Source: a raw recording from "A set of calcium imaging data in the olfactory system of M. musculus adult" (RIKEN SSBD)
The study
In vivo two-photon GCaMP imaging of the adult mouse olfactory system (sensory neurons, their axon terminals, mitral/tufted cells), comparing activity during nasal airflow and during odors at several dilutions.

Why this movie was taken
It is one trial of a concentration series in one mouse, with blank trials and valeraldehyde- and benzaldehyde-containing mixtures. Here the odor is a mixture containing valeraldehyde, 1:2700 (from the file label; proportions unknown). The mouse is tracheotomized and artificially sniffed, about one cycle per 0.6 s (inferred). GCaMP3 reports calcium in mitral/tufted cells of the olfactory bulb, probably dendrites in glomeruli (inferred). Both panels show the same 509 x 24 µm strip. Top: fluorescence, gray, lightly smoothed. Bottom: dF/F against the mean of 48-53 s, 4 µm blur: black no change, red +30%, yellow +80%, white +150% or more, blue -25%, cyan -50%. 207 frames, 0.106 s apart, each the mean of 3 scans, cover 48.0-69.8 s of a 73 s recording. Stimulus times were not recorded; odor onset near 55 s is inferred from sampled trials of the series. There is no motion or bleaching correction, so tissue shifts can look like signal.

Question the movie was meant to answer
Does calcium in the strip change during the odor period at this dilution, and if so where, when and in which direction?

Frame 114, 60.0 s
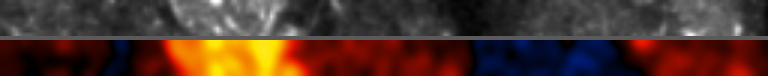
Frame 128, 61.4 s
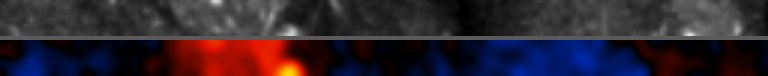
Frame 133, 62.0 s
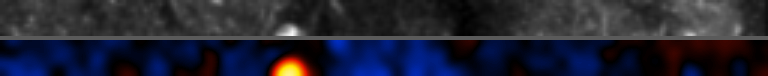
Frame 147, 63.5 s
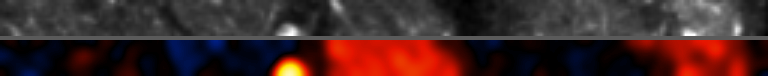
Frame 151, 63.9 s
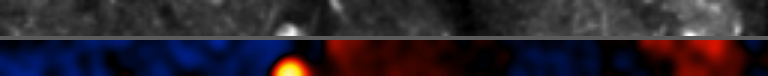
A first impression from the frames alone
A rounded structure accumulates signal for about 5 s, peaks after the odor response collapses, and ignores the sniff rhythm. Seen: it brightens from about 57.3 s, keeps climbing while the adjacent glomerulus falls to baseline (61.4-62.0 s), tops out at 110-125% near 62.8 s and fades to about 25% by 69.8 s, without sniff-sized swings. Slow clearance alone cannot raise signal after drive ends. From earlier notes: a similar course occurs at 1:8100 and a much weaker one in the blank. Inference: it may be a tufted or other juxtaglomerular cell body that integrates slowly, fires late when inhibition lifts, or has strong calcium buffering. Internal calcium release is another possibility. Its slow envelope overlaps the late rhythm next door, so the two could share a cause.

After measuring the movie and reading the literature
A bulb cell that keeps brightening after odor
In one mouse, a small cell-like body beside a smell-processing unit brightens slowly in 4 of 4 odor trials and, in 3 of 5 trials including the one blank, steps up at about the time the stimulus is presumed to end.

No stimulus trace, second label, spike record or cell identity exists for this movie, so offset timing, cause and mechanism are untested. What follows is one body in one mouse, one trial per condition.

Seen: beside the strong glomerulus lies a rounded body about 12 µm wide, half cut by the strip edge. It barely changes in the first two seconds, brightens from about 57.4 s, climbs while the glomerulus declines, peaks near 63.0 s and remains above baseline at 69.8 s. The reader's amplitudes agree with the displayed colours. In-plane shifts are far smaller than the body.

Two corrections. The climb is a slowing ramp followed by a faster rise at 61.4-62.6 s as the glomerulus collapses. And sniffing is not simply ignored: a weak ripple at the sniff frequency appears at 1:2700 and 1:900, none at 1:8100 or in benzaldehyde. A slow signal would hide such a ripple anyway (inference).

Repeats: the delayed ramp occurs in 4 of 4 odor trials. The late step occurs in 3 of 5 trials: 1:2700, 1:8100 and the blank. In each, none of 220 other regions changes as much. At 1:900 and in benzaldehyde there is no step. The blank is the most informative: the strong glomerulus is silent, yet the cell steps up. But a neighbouring territory was active in that trial and fell at about the same time, so an airflow or channel effect is possible.

Against my reading: the step exceeds other moments in the trace only modestly, and ties or falls below an onset value under the strongest neuropil subtraction. A leaky integrator fits the three valeraldehyde trials well. Decay is faster in benzaldehyde (1.2-1.8 s) than here (2.8-3.0 s), suggesting ongoing drive, but slower at 1:8100 and 1:900, so slow clearance is weakened, not excluded.

I favour a cell with a delayed response plus, in some trials, an OFF or rebound component. A glial cell or a glomerulus outside the strip remain possible.

The kind is known. PMC4219419 reports slow rises and late peaks in mitral cells and glomerular interneurons, and no OFF responses in almost 1000 external tufted cell-odor pairs. PMC3578271 reports OFF cells as 3% of responding juxtaglomerular cells. What is left as new is the combination in one body, with a step in the blank. The source paper could not be read and may plot this cell.

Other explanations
1. Slow integration or calcium buffering alone, about 15%. For: leaky-integrator R2 0.93-0.97 at 1:2700, 1:8100 and 1:900; slow decay at 1:8100 and 1:900; no step in 2 of 5 trials. Against: step in 3 of 5 including the blank with a silent glomerulus; faster decay in benzaldehyde.

2. Astrocyte calcium or internal release, about 12%. For: seconds-long delay; PMC3578271 notes astrocyte responses to 10-s odors. Against: mitral/tufted expression (itself inferred); labelled glia there mostly under 15% dF/F, though with dye and 2-s pulses.

3. Drive from a glomerulus outside the 24 µm strip with its own late response, about 10%. For: the body is cut by the edge. Against: nothing; not testable here.

4. Focus or tissue shift, about 3%. Against: small shifts, static centroid, neighbours at baseline while the cell is bright. A z-shift cannot be formally excluded without a second label.

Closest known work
Nearest opened: PMC4219419, mouse bulb calcium imaging with 1 s and 15 s odors. Same: mitral cells and glomerular interneurons can rise and decay slowly, some increase throughout the odor, only about 25% of their responses peak within 3 s; OFF responses occasional in mitral cells, rare in glomerular interneurons. Differs: tufted cells fast, no OFF responses in almost 1000 eTC-odor pairs. Left as new: a ramp and an end-of-stimulus step in one body, the step also in a blank; not seen in the passages read.

PMC3578271 (opened): OFF cells, 3% of responding juxtaglomerular cells, latency following stimulus duration. Differs: dye loading, 2 s pulses; no ramp-plus-OFF cell in passages read.

PMC6597857 (opened): artificial inhalation. Same: diverse mitral/tufted durations, even among sister tufted cells. Differs: inhalation-locked; little or no evidence of delayed periglomerular/short-axon responses.

PMC6397952 (abstract only): mitral/tufted cells selective for concentration decrements, likened to OFF. Differs: changes across inhalations, not a seconds-long ramp.

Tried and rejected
Leaky integration as sole account: not excluded at 1:8100 and 1:900; poor in the blank; misplaces the peak here. Neuropil contamination: four subtraction variants keep the step in the same 3 trials, but the strongest makes it tie with or fall below an onset value at 1:2700 and 1:8100 and moves the benzaldehyde peak from 62.9 to 62.0 s. 'Step in every odor trial': rejected, 2 of 4. 'Ignores sniffing': not upheld at 1:2700 and 1:900. In-plane drift: rejected.

Could processing have produced it? The 3-scan mean (0.106 s per frame) and the 4 µm blur cannot create a 12 µm body or a change over seconds; the rise is visible in the unblurred gray panel. Normalising to a dim baseline inflates percentages. The excerpt starts at 48 s and ends at 69.8 s, so the full decay is unseen. The 24 µm strip cuts the body and hides its dendrite; in the blank it lies about 8 px right and 2 px down, so that amplitude may be underestimated.

